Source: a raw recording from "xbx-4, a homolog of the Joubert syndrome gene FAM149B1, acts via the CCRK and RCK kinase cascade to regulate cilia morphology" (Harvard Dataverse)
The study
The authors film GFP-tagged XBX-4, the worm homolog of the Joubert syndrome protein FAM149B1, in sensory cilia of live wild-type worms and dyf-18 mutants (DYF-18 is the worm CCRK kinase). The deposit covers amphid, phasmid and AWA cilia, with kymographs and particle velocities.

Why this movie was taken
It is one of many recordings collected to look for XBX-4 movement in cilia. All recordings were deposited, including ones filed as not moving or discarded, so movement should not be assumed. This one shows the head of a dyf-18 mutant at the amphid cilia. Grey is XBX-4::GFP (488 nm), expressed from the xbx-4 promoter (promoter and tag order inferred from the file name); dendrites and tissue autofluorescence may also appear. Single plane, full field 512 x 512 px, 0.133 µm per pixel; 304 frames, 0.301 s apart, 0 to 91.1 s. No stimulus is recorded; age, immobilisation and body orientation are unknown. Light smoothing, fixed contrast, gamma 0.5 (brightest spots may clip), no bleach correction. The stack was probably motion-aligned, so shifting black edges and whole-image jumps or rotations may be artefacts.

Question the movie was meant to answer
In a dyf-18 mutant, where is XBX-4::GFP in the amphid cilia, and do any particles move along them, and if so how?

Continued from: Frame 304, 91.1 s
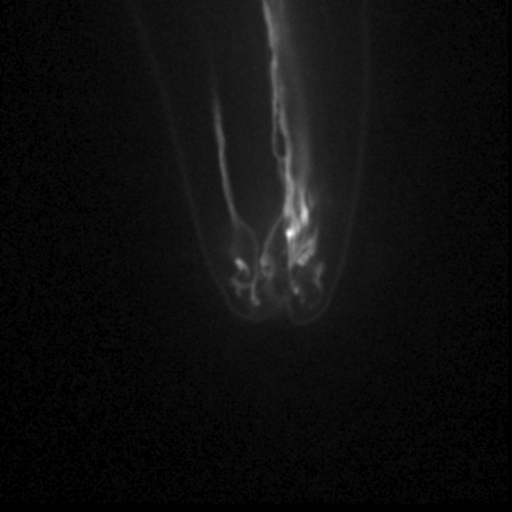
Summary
In a worm's head, amphid dendrites carry proteins forward to ciliary bases, where intraflagellar transport (IFT) normally moves selected cargo into and along sensory cilia. In this dyf-18 mutant, XBX-4::GFP fills dendrites and stays concentrated in two swellings at the bundle's end from 0 to 91.1 s. A third swelling shows when the focus shifts. They lie about 10.5–14.5 µm behind the nose tip, near where amphid transition zones sit in wild type, 9–13 µm (PMC3965213), so they are probably at or just behind ciliary bases. Oblique strands beyond them, probably cilia, also contain XBX-4, as do smaller endings near the nose.

Most visible change comes from the head. It turns by two to three degrees at about 12, 27, 67, 71–73 and 90 s, with smaller turns between, and carries all endings along. It tilts at about 33–35.5 s and largely reverses by 39.1 s. At 42.1–42.7 s it tilts abruptly, and the new view largely persists: the bundle's outer side stays dim while a thin arch and side loop stay clearer. Both were already faintly visible at 0 s, so they are lasting neurites rather than newly filled ones. The whole field dims by about a third, probably mostly by bleaching. The pools look retained or steadily replenished, but the movie cannot tell which.

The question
The movie answers this partly. Location is fairly clear: XBX-4 lies in dendrites and dendrite-end swellings throughout, and in probable cilia, well separated at 65.2 s. Without a ciliary marker, bases and cilia are not firmly identified.

No movement was found. Corrected for head motion and followed at every frame, the clearest dendrites, the forked branch, the arch, the inner edge of the bundle and one oblique strand show stationary structure and no sloping tracks. Artificial particles 15% brighter than their surroundings, moving at 0.7 µm/s, would have been plain there. Dim, very frequent or crowded trains could still be missed, especially during tilts. Two wild-type recordings tested the same way gave no clear tracks either, so this is not evidence that losing DYF-18 stops XBX-4 transport.

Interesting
1. The probable cilia start at different swellings and converge toward the bundle's inner edge, from which a thin line runs on to a bead near the nose (65.2 and 91.1 s). Strands also converge in a wild-type recording, as expected for channel cilia gathering toward the pore, so this is not a sign of misguided cilia. Confidence in the convergence is high, in cilium identity moderate. Add a channel-cilium label and a transition-zone marker, and measure lengths in z-stacks, because dyf-18 loss elongates cilia (PMC9391949).

2. XBX-4 also fills thin processes outside the main bundle: a branch of about 12 µm ending in a bead near the nose (0 and 66.7 s) and the arch reaching a midline patch. They may be labial or cephalic neurons, or unusual amphid endings such as an overlong cilium; xbx-4 expression is described in dye-filling amphid and phasmid neurons (PMC13126320). Their presence is clear; their identity is a guess. Cross in cell-specific red markers.

3. The swellings stay brightest while the head moves. They could be periciliary stores, perhaps enlarged by slow entry, or simply thick, overlapping endings; wild-type recordings also show bright swellings there, so their presence alone is not a mutant effect. Confidence in persistence is high, in storage low. Photobleach one swelling, measure recovery, and compare with untagged GFP and wild type.

